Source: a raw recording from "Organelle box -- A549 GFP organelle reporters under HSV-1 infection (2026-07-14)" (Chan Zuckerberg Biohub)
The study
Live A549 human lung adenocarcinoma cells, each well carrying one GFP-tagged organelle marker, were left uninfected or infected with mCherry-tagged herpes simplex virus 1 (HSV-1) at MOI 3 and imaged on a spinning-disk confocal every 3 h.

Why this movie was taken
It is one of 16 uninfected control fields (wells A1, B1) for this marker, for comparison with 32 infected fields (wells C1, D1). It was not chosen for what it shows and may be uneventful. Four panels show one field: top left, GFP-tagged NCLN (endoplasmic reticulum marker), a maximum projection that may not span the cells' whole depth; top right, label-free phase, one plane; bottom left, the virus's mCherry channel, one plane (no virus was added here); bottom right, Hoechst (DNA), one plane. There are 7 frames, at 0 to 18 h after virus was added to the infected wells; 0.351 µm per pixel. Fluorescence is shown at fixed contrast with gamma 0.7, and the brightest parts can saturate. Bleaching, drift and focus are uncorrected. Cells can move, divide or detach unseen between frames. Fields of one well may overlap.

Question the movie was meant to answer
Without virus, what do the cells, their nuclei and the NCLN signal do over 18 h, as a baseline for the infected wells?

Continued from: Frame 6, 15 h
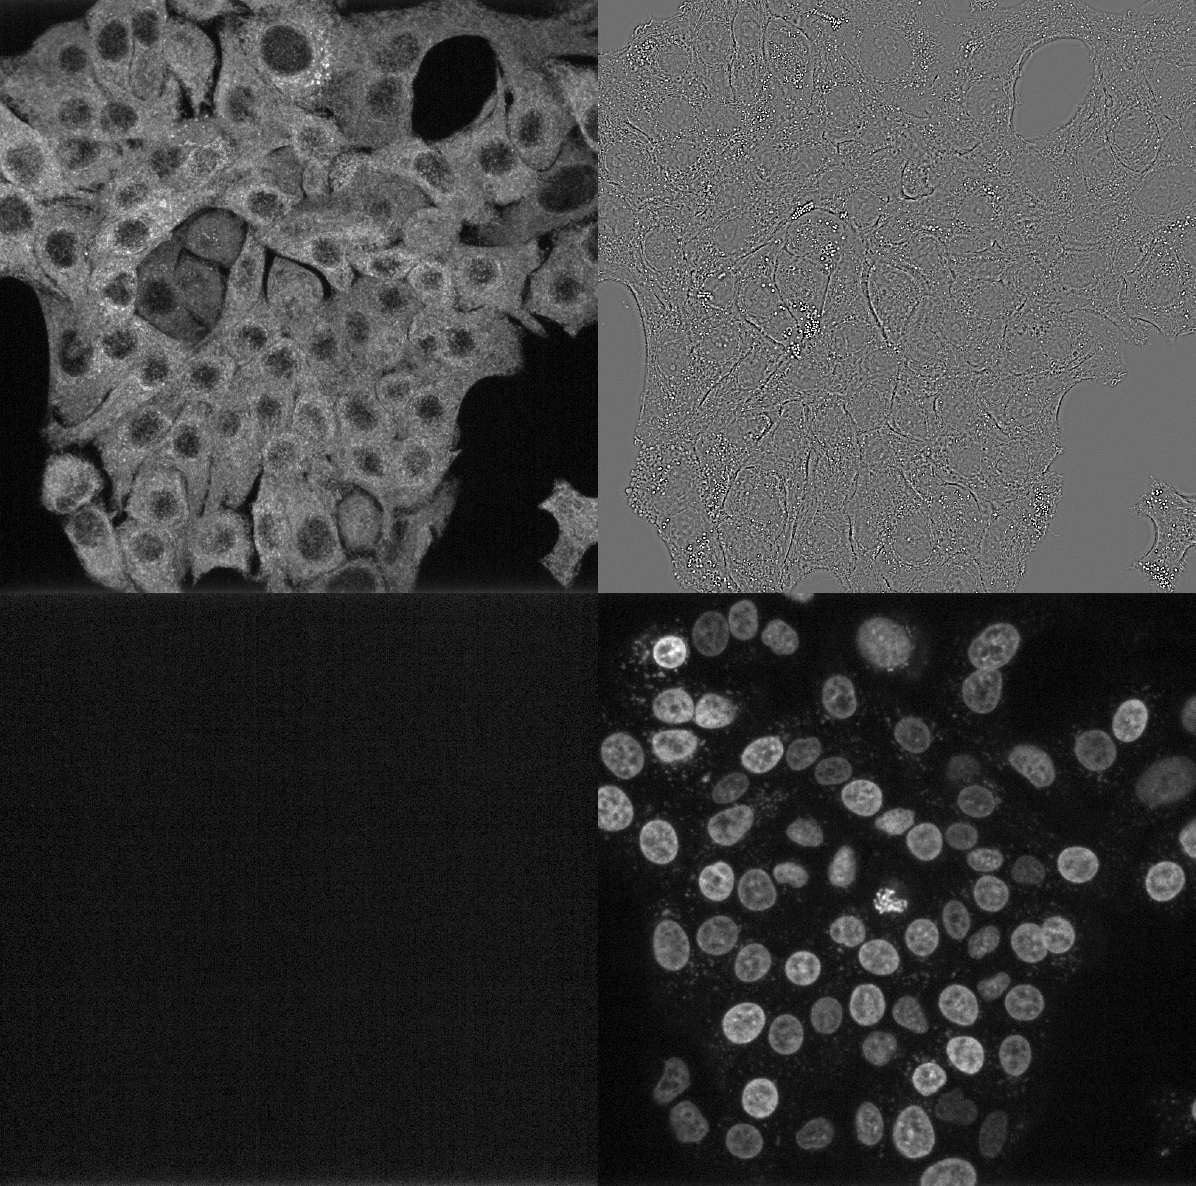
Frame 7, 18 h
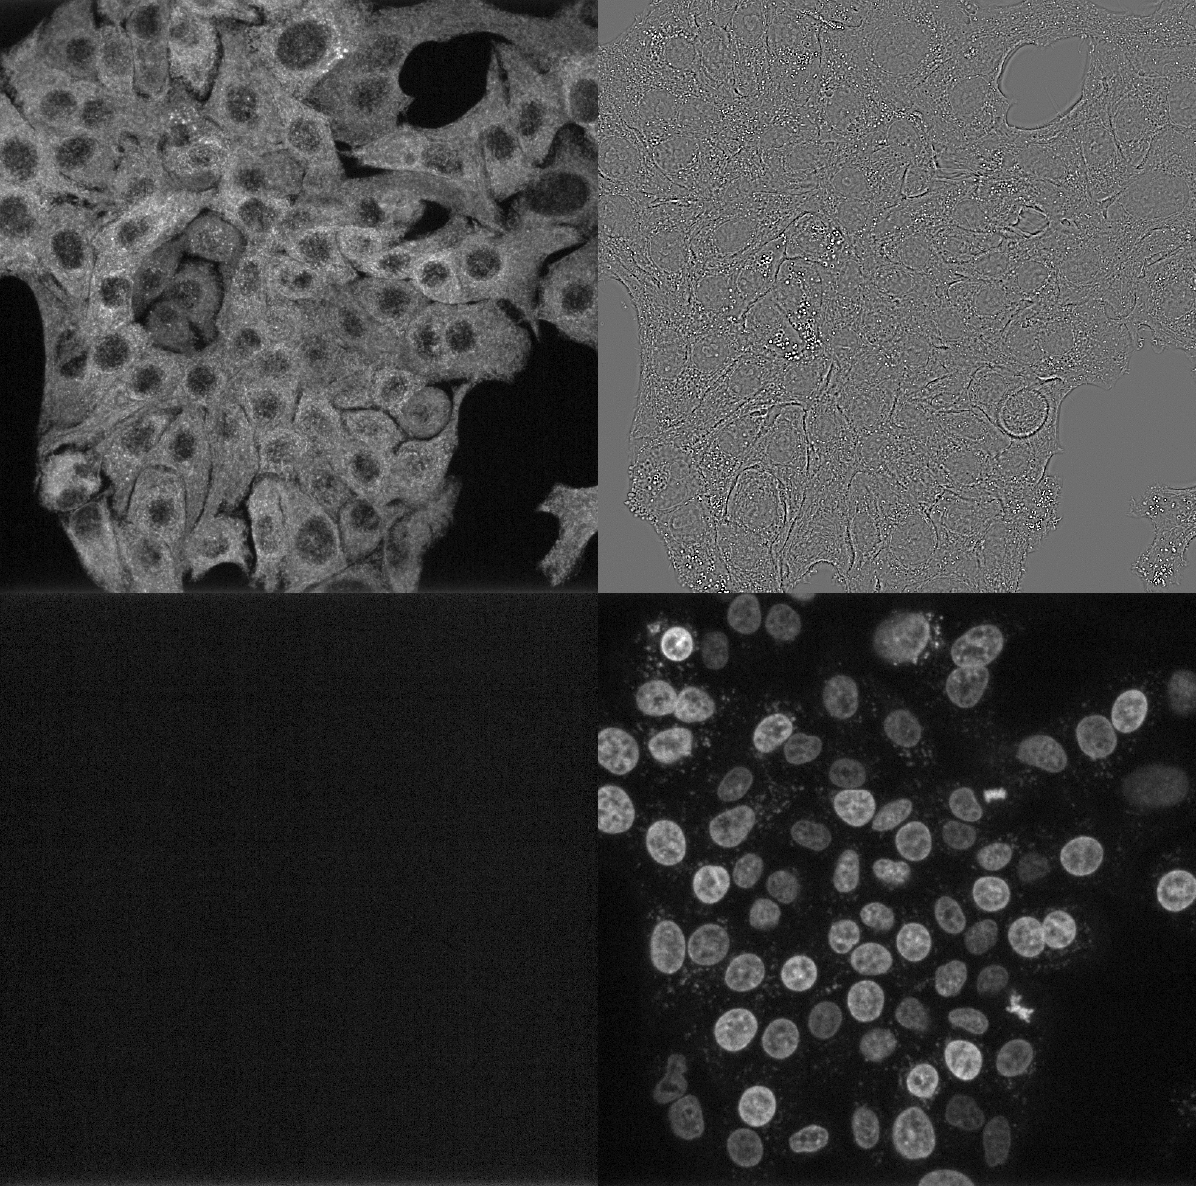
The uninfected epithelium is still proliferating as the movie ends. The 15 h prometaphase cell has probably divided: two small nuclei, one still lobed, lie in flattened cells around its site, and the gaps beside it have closed. Among the NCLN-poor cells, the nucleus that stayed in interphase at 15 h has given way to two, making four. That slight lag fits siblings cycling nearly in step with inherited low expression. A single nucleus toward the right margin has probably also divided. In the lower-edge pair, the daughter that was rounded at 15 h has now regained its NCLN void, so ER and nuclear shape can take more than 3 h to settle after telophase.

Two cells are newly in division. At the right margin, one has rounded up with a ragged chromosome mass and no interphase-type NCLN void, suggesting prometaphase. Higher up, a compact bar only 8 µm long could be a metaphase plate or one of two separating masses, its partner out of the focal plane; it probably comes from the dim nucleus nearby.

The rounded lower-left daughter now has a pinched nucleus. One of its two NCLN-poor areas lies within the lower nuclear lobe and is probably its returning void; the other only partly overlaps the upper lobe and could be a vacuole. Stress is possible, but death is not shown.

Overall, the control baseline is repeated division, shifting cell contacts and a persistent grainy ER, with mCherry blank. Rounding and a missing NCLN void, which can outlast mitosis by hours, therefore need not indicate infection.

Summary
A549 epithelial cells combine growth, motility and division, and the ER is carried through each mitosis. In interphase, GFP-NCLN marks a grainy ER network that fills the cytoplasm and is low over most nuclei. At mitosis, cells round up, condense their chromosomes and lose that NCLN void, as expected when the nuclear envelope opens and its membranes are absorbed into the ER (PMC3501164). Daughters then rebuild nuclei and re-spread.

Cells were in mitosis at 0, 6, 9, 15 and 18 h, and newly separated or telophase daughters were present at 9 and 12 h. The 6 h metaphase cell had probably become two flattened cells by 9 h, so exit can fit within 3 h. Recovery is not always that quick: one lower-edge daughter of 12 h was still rounded, lobed and without a void at 15 h, regaining it by 18 h. Visible nuclei rose from about 63 to about 79. Roughly a dozen probable divisions explain most of the rise, although cells also crossed the field edge; this is slower than the roughly 24 h doubling reported for A549 (PMC7781920). The island extended and shifted its contacts throughout, leaving some ground open.

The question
Without virus, the cells kept dividing and moving, nuclei mostly stayed oval with textured chromatin, and the ER stayed a grainy network. The mCherry channel stayed blank. The answer is clear for these qualitative features: 0 and 18 h show the persistent organisation, 6, 9 and 15 h show mitosis, and 9 and 12 h show its completion. Two cautions matter for the infected wells. Some rounded or compact interphase cells also lack an NCLN void, so chromosomes, not the void, identify mitosis. Hoechst in nuclei fell by about 28% over 18 h, mostly by 12 h, and by similar amounts in two other uninfected fields, so dimming alone is not a viral effect. In one infected field, by contrast, mCherry rose and many nuclei came to show chromatin as a thin rim, which no nucleus here does.

The answer is partial for rates, because 3 h gaps hide divisions and lineages, and for NCLN level. Mean NCLN over the cells rose about 18% by 3 h, then fell to about 14% below its start, while the field's total ended about 12% higher as cells covered more ground. Two other uninfected fields also ended 12 to 19% lower in mean, with higher totals. Spreading and thinning fit this, but bleaching and altered expression cannot be separated.

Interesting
1. *An NCLN-low family.* Two neighbouring NCLN-poor cells became three by 15 h and four by 18 h, their NCLN mostly 15 to 35% below the field's typical level. This could mean heritable low expression in siblings cycling nearly in step. I am fairly confident of the persistence, less so of kinship. Frequent imaging with lineage tracking, then sorting and regrowing dim cells, would test it.

2. *A large, granular cell that did not visibly divide.* The nucleus of the cell near the top grew from about 185 to 293 µm² in outline, while the median rose only from 120 to 140 µm². Granules beside it were bright in NCLN and, in several frames, in Hoechst. It might be polyploid, flattening or senescent with lipofuscin; this is speculative. Integrated DNA content, EdU, senescence-associated β-galactosidase and unlabelled autofluorescence controls would help.

3. *Unequal daughters at the lower left.* After division by 9 h, one daughter stayed rounded and beaded and had a pinched nucleus by 18 h, while its sister flattened and regained a clear NCLN void. The mother was already rounded and beaded at 0 h, so poor attachment at the island's edge is an alternative to unequal stress or a division error; confidence is low. Longer, faster imaging with caspase, membrane and adhesion reporters would distinguish these.

